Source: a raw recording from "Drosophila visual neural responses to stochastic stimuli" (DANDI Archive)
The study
The authors imaged neurons of the motion-detection circuit in the optic lobe of living fruit flies during visual stimulation. They altered ion channel expression in single cell types to ask how the timing of excitatory and inhibitory inputs relates to the speed tuning of the direction-selective T4 and T5 cells.

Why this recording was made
It is one of many, covering manipulated and control flies. This female overexpresses the potassium channel slowpoke in Mi1, an excitatory medulla input to T4. Mi1 carries GCaMP6f, which brightens as calcium rises. Two-photon imaging, 930 nm excitation; one grey fluorescence panel. The clip runs 0 to 59.69 s in 195 frames, each the average of 4 raw frames (about 0.31 s at the stated 13 Hz; the series header says 3 Hz, taken to be an error), so faster changes are blurred. It is an excerpt (raw frames 8689-9468 of 11576). Scale and stimulus times are not stored. Frames appear already motion-corrected: black margins and jumps can remain, and 29 raw frames shifted by over 8 px were moved back. Smoothing 1 px, fixed contrast, no bleaching correction. Horizontal stripes or uniform flicker are probably stray stimulus light.

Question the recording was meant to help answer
How does calcium in Mi1 neurons vary over time during visual stimulation when slowpoke is overexpressed in them?

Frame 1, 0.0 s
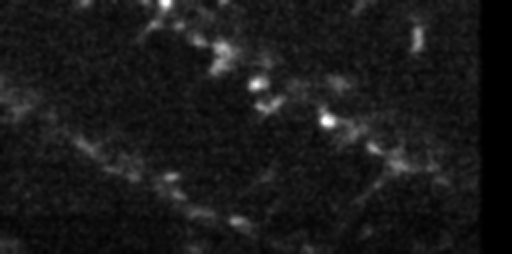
Mi1 neurons repeat once per visual column in the medulla, each sending a thin neurite through the layers with arbors at set depths, known from anatomy to be M1, M5 and M9-10. Here the arbors line up as two roughly parallel bands, one of bright, separate clumps and one dimmer and more continuous. From the brighter band a thin neurite runs partway toward the other, as expected of a columnar cell linking two layers. Which layers these are is not marked; M9-10, where Mi1 contacts T4, is probably one of them.

In other work, Mi1 depolarises when light increases: L1 releases less glutamate, lifting inhibition from Mi1, which then excites T4 with acetylcholine. Slowpoke is a potassium channel opened by calcium and depolarisation, so extra copies should hasten repolarisation and could shorten or weaken Mi1's calcium responses, changing when excitation reaches T4. GCaMP6f follows that calcium, though its own kinetics and the frame averaging blur fast changes.

For now the arbors differ in brightness, with a few intense spots, probably boutons or dense arbor knots. A single frame cannot separate high calcium from more indicator or more neurite in focus, so this is only a reference for later changes.

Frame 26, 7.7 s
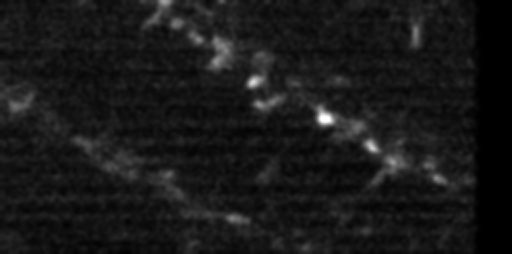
Mi1 calcium shows no lasting change across a layer over these 7.7 s, but one small part of the dimmer layer probably fires briefly. Its end bouton roughly doubles in brightness at 2.2 s and is back near its starting level by 3.7 s, while the processes next to it stay as they were. A rise over two or three averaged frames and a decay over about 1.5 s suit GCaMP6f reporting a short calcium entry in one arbor; a depth change would have to be very local.

The brightest knot in the other layer dims by about a quarter at 4.0 s and stays low until 5.8 s, before recovering at 6.5 s. The oblique process beside it dims too, though the arbors remain sharp and the other boutons do not follow. This suggests a calcium fall in one column more than blur, with a small depth shift still possible.

Horizontal stripes, probably stray light from the display, begin at 3.4 s, after the end bouton's peak and shortly before the knot dims. One coincidence cannot show a response. Elsewhere the same boutons stay bright, so most of their brightness probably reflects dense neurite, indicator or steady basal calcium. Without stimulus times, nothing here isolates slowpoke's effect.

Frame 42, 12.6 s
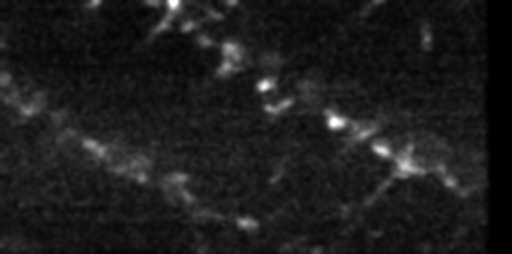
Calcium probably begins to rise in two neighbouring Mi1 columns of the brighter layer near the end of this interval. From 11.4 s the brightest knot and the oblique process beside it brighten together, the process nearly doubling by 12.0 s. By 12.3–12.6 s the adjacent bouton and the branch point are about 1.5 times as bright as at the start, and the thin neurite can be followed farther toward the dimmer layer. The bouton beside the V-shaped neurite and the end bouton of the dimmer layer do not rise with them, so stray light or a shared refocusing explains this poorly. A local depth change could still add to it, since the tissue shifts at 12.6 s and the knot dims in that frame.

Earlier changes are mostly movement, probably because the fly moves. At 8.6, 10.2 and 11.1 s arbors in both layers look smeared or doubled, and the knot regains its compact form when they sharpen at 9.2 s.

The stripes end at about 8.3 s, so these rises start while the display gives no visible stray light, without a layer-wide response.

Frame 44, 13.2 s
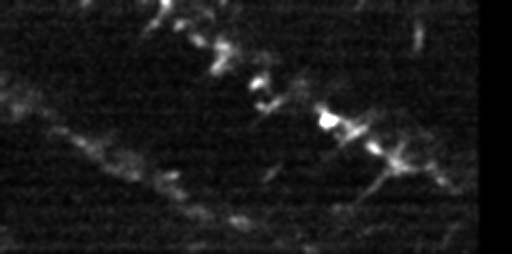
Calcium probably peaks in one Mi1 column. The knot and the oblique process beside it brighten together at 12.9 and 13.2 s, the process to about twice its level at 10.5 s, so they are probably parts of one arbor. The rise began near 11.4 s and was interrupted by the movement at 12.6 s, so the jump to 12.9 s is partly recovery from that shift. The adjacent bouton and branch point, which probably belong to the next column, hold the gain they had reached and the bouton edges up.

Focus is a weaker explanation than calcium. At 13.2 s the rest of both layers looks much as it did at 10.5 s, and the V-shaped neurite's bouton and the dimmer layer's end bouton are little changed, yet the knot and its branches are clearly brighter. The background lifts in the first of these frames but darkens again while the knot stays bright, so stray light does not account for the gain. The knot has reached the top of the display range, which hides the true size of the peak.

Stripes return at 13.2 s, after the rise, so their return cannot have caused it. Nothing here separates slowpoke's effect.

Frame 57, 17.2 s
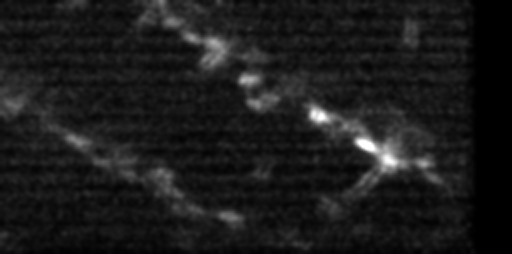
Calcium probably rises strongly in a second Mi1 column as the first declines. By 14.2 s the adjacent bouton, branch point, thin neurite, its end swelling and the loop of fine branches all brighten together, to at least twice their level in the first 10 s, and the bouton reaches the display ceiling. Because these parts rise as one connected shape, they are probably one cell's arbor, and the newly visible loop and fine processes are that cell filling with signal. At 16.6–16.9 s the rest of both layers looks much as it did at 10.5 s, yet this arbor is more than twice as bright, so a depth change cannot readily explain it.

The dip at 15.4 s comes in a blurred frame in which the bouton beside the V-shaped neurite dims too, so it is mostly movement. The signal is high again by 16.6 s and survives the doubling of the neurite at 17.2 s.

The knot and its oblique process fall by 13.8 s and remain near their earlier level, which fits calcium clearing from the first column. Stripes began at 13.2 s, about 1 s before the jump, but this column was already rising at 12.3 s. Calcium that stays up for 3 s is not what faster repolarisation alone would predict, though without a control nothing can be said about slowpoke.

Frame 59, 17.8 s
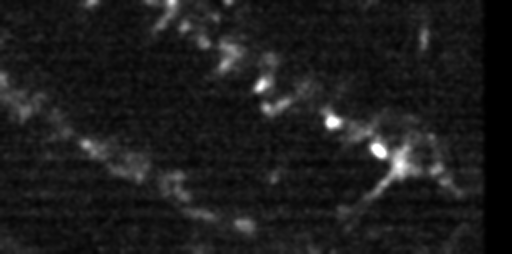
Calcium stays high in the Mi1 column of the adjacent bouton, still at least twice its level in the first 10 s, while the brain settles after a movement. The neurite that looked doubled at 17.2 s is a single thin process by 17.5 s, so the doubling was one neurite averaged at two positions. The knot and the adjacent bouton draw into compact spots at the same time with little change in total brightness, and the bouton beside the V-shaped neurite brightens as it sharpens. Refocused light explains these changes without extra calcium entry.

A small depth change probably continues: a short oblique process between the knot and the adjacent bouton is distinct at 17.5 s and diffuse by 17.8 s. The branch point dims slightly as the bouton next to it stays intense, too little to separate calcium from focus. The stripes weaken by 17.8 s without a shared change in either arbor layer.

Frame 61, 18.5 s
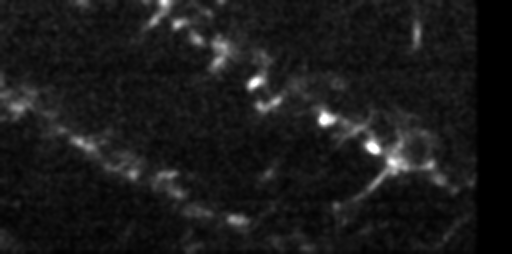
Mi1 calcium stays high in the adjacent bouton's column and changes little elsewhere; the brain moves and then comes to rest in a new position. At 18.2 s the neurite leaving the branch point breaks up and fades, and the bouton beside the V-shaped neurite softens. By 18.5 s both are sharp again and the tissue has shifted. A loss and return within two averaged frames, with sharpness and brightness changing together, fits movement better than a calcium dip. The adjacent bouton and branch point end slightly less bright than at 17.5 s but still about twice their starting level.

The sharper view shows the active cell's anatomy: thin processes form a loop beside the branch point, and the neurite ends in a small swelling, all brighter than in the first 10 s because this cell's signal has risen. The oblique process beside the knot reappears as crossing fine branches. The dimmer layer separates into clumps, so its earlier continuous look was partly blur. The knot and adjacent bouton stay near the display ceiling, where modest calcium changes would be hidden. The stripes largely vanish by 18.5 s without a clear Mi1 response.

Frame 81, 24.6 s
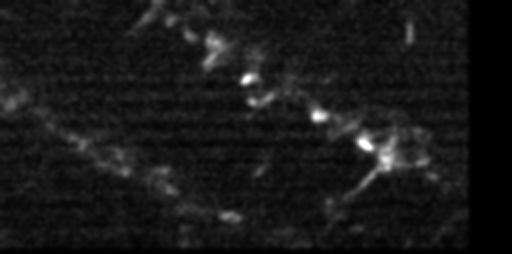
Calcium stays raised in the adjacent bouton's Mi1 column for nearly all of these 6 s, then dips for about a second. The bouton, branch point, neurite and loop remain about twice as bright as at the start through 23.1 s, across many small movements, so the signal is a sustained one in one cell and is hard to blame on focus. It outlasts the whole stripe-free interval from 18.5 to 23.4 s.

From 23.4 to 24.0 s the bouton and branch point lose about a third of their brightness, and by 24.3 s the bouton has recovered. The arbors are not obviously smeared and the brain lies near its usual position at 23.7 s; it is farther displaced at 24.6 s, when the signal is back. Sideways movement therefore does not explain the dip. It begins as the stripes return, so a brief loss of excitation is possible, but one instance cannot show it and a slight depth change could contribute. The bouton beside the V-shaped neurite also softens, while the end bouton of the dimmer layer barely changes.

The knot behaves differently: it declines gradually, by about a third from 18.5 to 23.7 s, as its own calcium probably falls. Background light rises at 22.5 s without a layer-wide response, and slowpoke's contribution stays unknown.

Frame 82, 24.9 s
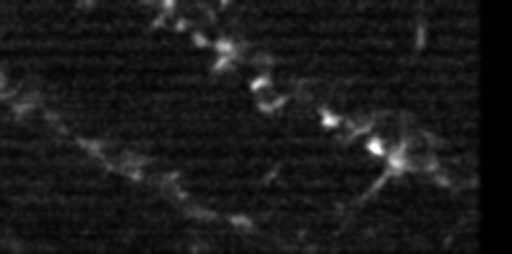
Mi1 calcium shows no shared rise or fall over this 0.3 s, and the adjacent bouton's column stays at about twice its starting level. The brain moves again, and the imaging plane now cuts the arbors at a slightly different depth. Both layers shift together. The knot gains a short side process, the oblique process beside it becomes a crisp branch, and the V-shaped neurite loses its round end swelling. The long neurite from the branch point fades toward its tip, and the loop beside it weakens. Such mixed changes in outline fit a new optical section better than a change in calcium.

The bouton beside the V-shaped neurite dims slightly while the adjacent bouton stays intense. A local calcium fall is possible, but the bouton also changes shape. The knot and adjacent bouton keep their brightness across this displacement, which is larger than the one at 23.7 s, so sideways movement alone is an unlikely cause of the dip seen then.

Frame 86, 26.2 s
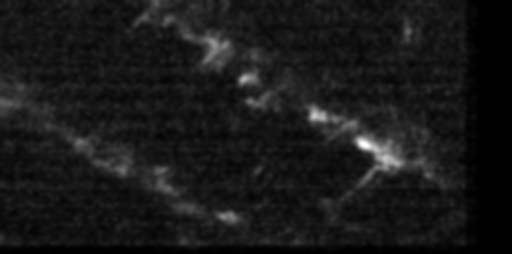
Calcium may rise briefly in one Mi1 column and ease in another before the brain moves again. In the brighter layer, the clump beyond the V-shaped neurite brightens by about a third between 24.6 and 25.5 s and has fallen back by 26.2 s, without its neighbours sharing the gain. A short local calcium entry would look like this, although one peak frame cannot exclude a depth change.

Through 25.5 s the knot stays bright, then dims by 25.8 s without obvious smearing, while the adjacent bouton holds its raised level. Faster repolarisation with extra slowpoke could shorten calcium entry in this way, but one dip without stimulus times cannot show that. At 25.8 s the oblique process also turns diffuse, the long neurite fades toward its tip and the loop by the branch point becomes clearer, so a depth change is at least as likely.

By 26.2 s both layers have shifted together. The knot is stretched and still dim, and the adjacent bouton runs into the branch point, whose neurite is again visible farther along. Movement explains this better than a shared calcium change, and the end bouton of the dimmer layer stays about as bright.

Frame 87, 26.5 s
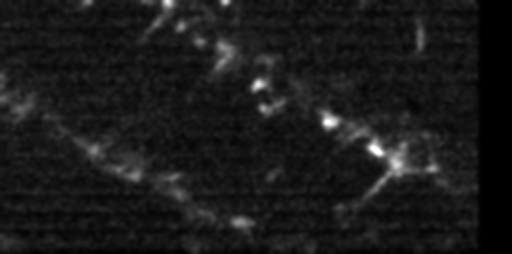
Mi1 calcium again shows no clear layer-wide change over this 0.3 s; the brain shifts and the arbors come back into sharp focus. The stretched knot draws into a compact, intense spot, the bouton beside the V-shaped neurite brightens as it tightens, and the adjacent bouton separates from the branch point, whose fine side branches and small swelling reappear. Because shape and brightness recover together across several columns, restored focus and less motion within the average explain the gain better than calcium entering all of them at once. The end bouton of the dimmer layer stays about as bright, so nothing suggests a signal shared by both layers.

The knot's quick recovery makes the fall suggested at 25.8 s more likely the start of this movement than calcium clearance in one column, though a brief dip is not excluded. Slowpoke's effect cannot be read from it.

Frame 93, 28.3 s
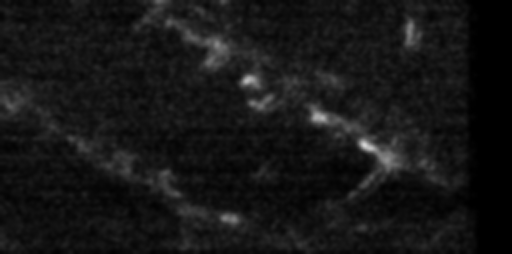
Calcium probably falls in the adjacent bouton's Mi1 column after a long raised period. The bouton holds about twice its starting level through 27.4 s. At 27.7 s it and the branch point lose about a quarter of their brightness while the arbors are still fairly sharp and have shifted only a little, and they stay down at 28.0 and 28.3 s. Less excitation of Mi1, or repolarisation hastened by extra slowpoke, could lower calcium this way, though a rise that lasted more than 13 s was not cut short.

The knot keeps its level until 27.7 s and fades at 28.0 s, when both layers have moved and look smeared and the loop beside the branch point is lost. Movement can explain the knot's loss at that moment. At 28.3 s the long neurite appears as two parallel lines, as when one process is averaged at two positions, so blur is still spreading light.

The end bouton of the dimmer layer is bright at 27.7 s, which argues against a fall shared by both layers. The stripes end at 28.3 s, after the fall began.

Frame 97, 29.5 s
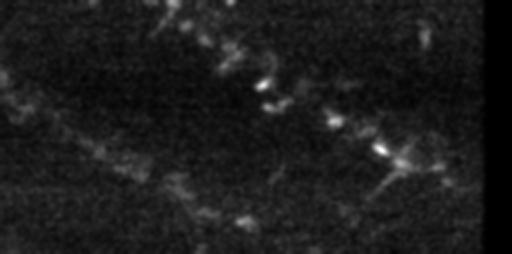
The brain settles, but the adjacent bouton's Mi1 column does not return to its earlier level, so its dimming at 27.7 s was probably a real fall in calcium. By 28.6 s the doubled neurite is one thin process again and the oblique process beside the knot is distinct, yet the bouton stays about a quarter below its level at 26.5–27.4 s and the branch point about a third below. At 29.2 s both layers blur and the main boutons dim, including the end bouton of the dimmer layer; by 29.5 s sharpness returns and the bouton is compact, still no brighter than at 28.9 s. It remains above its level in the first seconds, so calcium may still be partly raised.

The knot is compact but dull throughout, about a third below its level at 26.5 s. Calcium could be low in that column. The oblique process turns diffuse and the loop by the branch point is clearer by 29.5 s, so depth may contribute. The bouton beside the V-shaped neurite is comparatively bright at 28.6–28.9 s, which shows that the layer has not simply left focus. Nothing here isolates slowpoke's effect.

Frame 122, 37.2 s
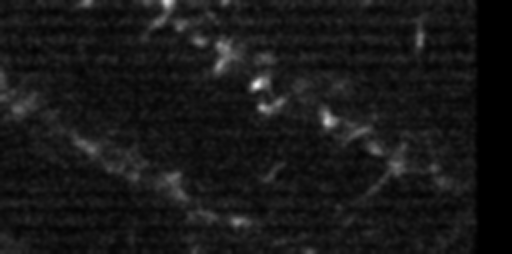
Calcium probably rises in the knot's Mi1 column while the neighbouring one completes its decline. The knot, dull at 29.5 s, brightens from 30.2 s and is near the display ceiling by 31.4–32.0 s, and its oblique process brightens with it. The adjacent bouton and branch point fade to their starting level by about 32 s. At 30.2 and 31.7 s the rest of both layers looks much alike, yet the knot is about one and a half times as bright and the adjacent bouton duller. Opposite changes in neighbouring columns suit cells viewing different parts of a pattern, and a uniform refocus would not produce them.

The knot does not stay up continuously. It dims at 33.8–34.5 s and peaks again at 35.7–36.0 s, when the adjacent bouton briefly brightens too. Stripes return at 33.4 s, after the knot's first rise, so they do not time it.

By 37.2 s the knot has lost nearly half its brightness and much of its rounded body, and the adjacent bouton is dim as well, while the oblique process and long neurite stay thin and crisp. Smearing does not explain this; calcium clearance probably does, with some depth change possible. The bouton beside the V-shaped neurite remains bright and the dimmer layer's end bouton changes little, so no layer-wide response is evident.

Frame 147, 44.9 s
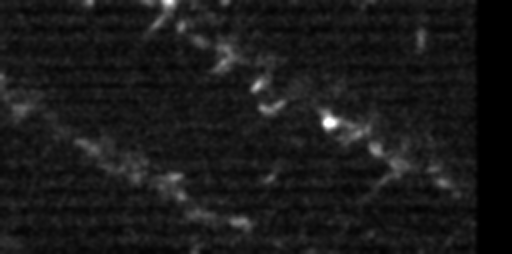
Calcium probably rises in the knot's Mi1 column, though focus adds to what is seen. The knot stays dull through 40.0 s, then roughly doubles to the display ceiling by 41.2–41.5 s, eases by 42.5 s, is low again at 42.8–43.7 s and brightens once more at 44.6–44.9 s. Its oblique process rises and falls with it, which suggests the two belong to one arbor.

The first rise is largest in that arbor but not confined to it. Around 41.5 s the adjacent bouton, the bouton beside the V-shaped neurite and a clump in the dimmer layer also brighten for a few frames, and the brain is displaced from 40.9 to 42.8 s, so part of the peak probably comes from a changed depth. The adjacent bouton and branch point stay near or below their starting level.

A useful comparison is 37.2 with 42.5 s: the long neurite and V-shaped neurite look alike, yet the knot is about one and a half times as bright at 42.5 s. This favours calcium entry, although the loop by the branch point is clearer then, so the depths are not identical.

Stripes return at 43.4 s, after the first peak, and slowpoke's effect remains unreadable.

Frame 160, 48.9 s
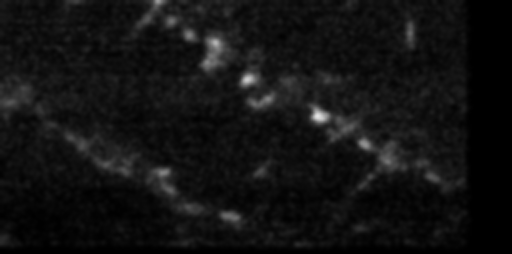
Calcium in the knot's Mi1 column probably peaks about half a second after 44.9 s and then falls. The knot and its oblique process brighten together to a maximum at 45.5–45.8 s, in sharp frames and without matching gains in the adjacent bouton or the V-shaped neurite's bouton. By 46.8 s the knot has lost about a third of that brightness, and it stays well below the peak through 48.9 s, apart from a small gain near 47.7 s. A rise and fall over about 2 s suits GCaMP6f.

Focus contributes at the start of the decline. At 46.2 s the brain's tilt or depth changes: the knot gains a bright side process, while the V-shaped neurite, its bouton, the long neurite and the dimmer layer's end bouton all fade. By 47.7 s the oblique process and long neurite are distinct again, yet the knot does not regain its peak, so refocusing does not fully account for the loss.

From 47.7 to 48.9 s the bouton beside the V-shaped neurite and the clump beyond it brighten. Modest calcium entry in those columns is possible, though the clump's outline changes and the tissue shifts. The stripes end at about 48.6 s without a layer-wide response.

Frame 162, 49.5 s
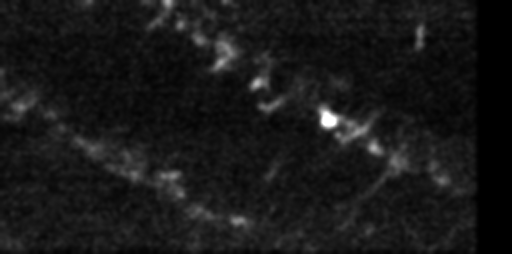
Calcium probably rises again in the knot's Mi1 column, although the brain moves during this interval. At 49.2 s both layers shift and their processes appear doubled, including the V-shaped neurite, so each was averaged at two positions and no calcium change can be read there.

By 49.5 s the arbors are sharp again and the knot is larger and at the display ceiling, about two-thirds brighter than at 48.9 s. Its oblique process brightens with it and shows crisp branches, as expected if both belong to one arbor. The rest of both layers looks much as it did at 48.0 s, when the knot was far duller, so a new depth is a weaker explanation than calcium entry. The bouton beside the V-shaped neurite is duller than before, and the adjacent bouton and dimmer layer show at most small gains.

The clump beyond the V-shaped neurite has resolved into a bent process, and the long neurite can be followed farther, so some change of section did occur. The bouton and clump lose brightness as their outlines change, which makes focus a likelier cause of their gains by 48.9 s than calcium entry.

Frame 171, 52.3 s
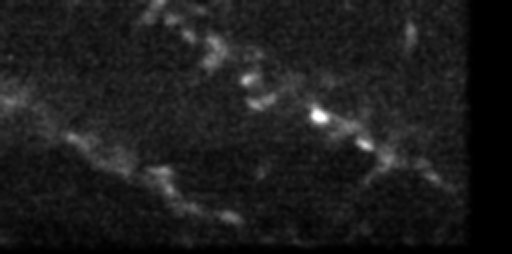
Calcium probably peaks in the knot's Mi1 column and then partly falls. At 49.8 s the knot enlarges and the branched oblique process beside it brightens strongly, while the V-shaped neurite and its bouton change little. By 51.1 and 51.4 s the arbors are sharp again after a movement that doubled them at 50.5 s, and the V-shaped neurite and oblique process look much as at 49.5 s, yet the knot is smaller and the oblique process dimmer than at 49.8 s. A rise and decay within about 1.5 s suits GCaMP6f and makes calcium entry somewhat more likely than the 49.5 s note allowed. Side branches at the branch point do change, however, so depth is not constant, and the knot's saturation hides its true size of response.

By 52.3 s the adjacent bouton brightens, but the oblique process is diffuse and the long neurite shortened, which suggests refocusing. The dimmer layer shows no matching peak, and slowpoke's effect on the decay cannot be judged without a control.

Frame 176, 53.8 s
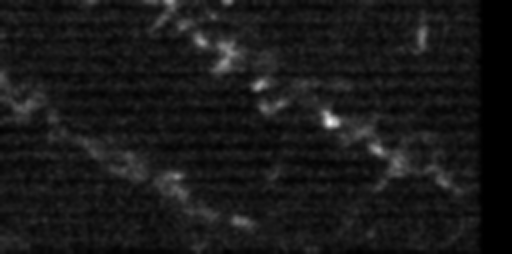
Calcium may ease slightly in the knot's Mi1 column and its neighbour, but movement and refocusing dominate this interval. At 52.6 s the arbors are sharp, the long neurite extends far toward the dimmer layer and the knot is at the display ceiling with a short side process. Both layers then smear at 52.9 s and processes double at 53.2 s, so the dimming there mostly reflects spread light.

When the arbors sharpen again at 53.5 s, the knot stays smaller than at 52.6 s, and by 53.8 s the adjacent bouton is duller too. The oblique process is diffuse and the neurite short, much as at 52.3 s, yet both spots were brighter then. Modest calcium clearance would fit. However, the knot keeps its side process, absent at 52.3 s, and the V-shaped neurite is fainter, so the depths differ.

The dimmer layer's end bouton barely changes, though the rest of that layer fades. Stripes return only at 53.5 s, after the dimming began, and do not time a response.

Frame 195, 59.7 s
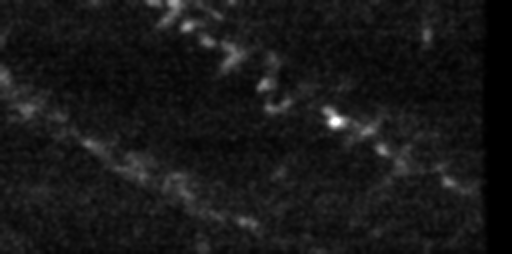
Calcium may rise slightly in the knot's Mi1 column at the end of the clip. At 55.7 s both layers smear and every bouton dims, including the dimmer layer's end bouton, so movement explains that loss; the partial return by 57.8 s is mostly resharpening. At 58.8 s, however, the knot is about a quarter brighter than at 57.5–57.8 s while the V-shaped neurite and branch point are still soft. Blur should dim the knot too, so some calcium entry is a reasonable explanation. It remains bright at 59.7 s although the background has darkened again, which argues against stray light.

The change is small, bringing the knot only to about its level in the first seconds and well below its peak at 49.8 s, and it wavers from frame to frame, so confidence is low. Depth still contributes, since the oblique process becomes crossing branches and the long neurite fades. The gain is local: the adjacent bouton and the bouton beside the V-shaped neurite end duller than at 54.8 s.

The stripes end at about 58.5 s, close to the knot's brightening, but without stimulus times this cannot be called a light response, nor can slowpoke's effect be judged.

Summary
Mi1 neurons carry light-increase signals through the medulla, column by column. In other work, light relieves Mi1 of inhibition driven by L1, through both glutamatergic and GABAergic routes (PMC6845231), and Mi1 is a cholinergic, putatively excitatory input to T4 (PMC5435463). Extra slowpoke should hasten repolarisation and so limit calcium entry. Here GCaMP6f reports Mi1 calcium in two arbor layers, with frequent brain movement.

The main event is a long signal in one column. The adjacent bouton, branch point, loop, neurite and its swelling rise together from about 12 s, reach two to three times their starting level by 14.2 s, stay high until 27.4 s apart from brief dips, and return to baseline by about 32 s. The neighbouring column, the knot with its oblique process, has shorter peaks near 13, 32, 36, 41, 45.5 and 49.8 s. The dimmer layer changes less; its end bouton doubles briefly at 2.2 s. No response is shared by a whole layer.

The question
The movie answers this partly. Mi1 calcium probably varies column by column, from peaks of one to two seconds to a rise of about 15 s. Focus is an unlikely cause of the long rise: frames in which the other arbors look alike, such as 10.5 and 16.9 s, differ more than twofold in this arbor alone. Several knot peaks pass the same comparison less decisively, and saturation hides their size. The last gain, at 58.8 s, is small.

Stripes recur every 10 s, for about 5 s each, from 3.4 s, so the display probably followed a regular schedule. No part of this view follows it reliably. One control fly brightens clearly in the stripe-free half, and another slowpoke fly also varies with the stripes; a second control shows no such pattern but has a slow local rise over several seconds. The long rise therefore cannot be credited to slowpoke. What was shown is unknown, and averaging blurs the fast kinetics slowpoke should alter.

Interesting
1. One column stays raised for about 15 s, through a whole stripe-free interval. Extra slowpoke did not prevent this. Sustained input or a change of behavioural state could cause it; the rise is fairly certain, its cause a guess. Known stimuli with behavioural tracking would test this.

2. The two neighbouring columns rise and fall separately: as the second jumps at 14.2 s the first has declined, and at 31–32 s they swap again. They may view different parts of the stimulus. Confidence is moderate. Receptive-field mapping with a second, calcium-insensitive fluorophore would test it.

3. The dimmer layer does not follow the long rise as a whole. In one control fly, arbors in both layers brighten together. The partner arbor here may lie outside the plane, or calcium may be compartmentalised within the cell; the first is simpler. Imaging single cells as volumes would decide.

4. Two other spots in the brighter layer fade by about 30% over the minute, while parts of the dimmer layer do not. Drift in depth or uneven bleaching is likelier than a calcium trend, but neither was measured.

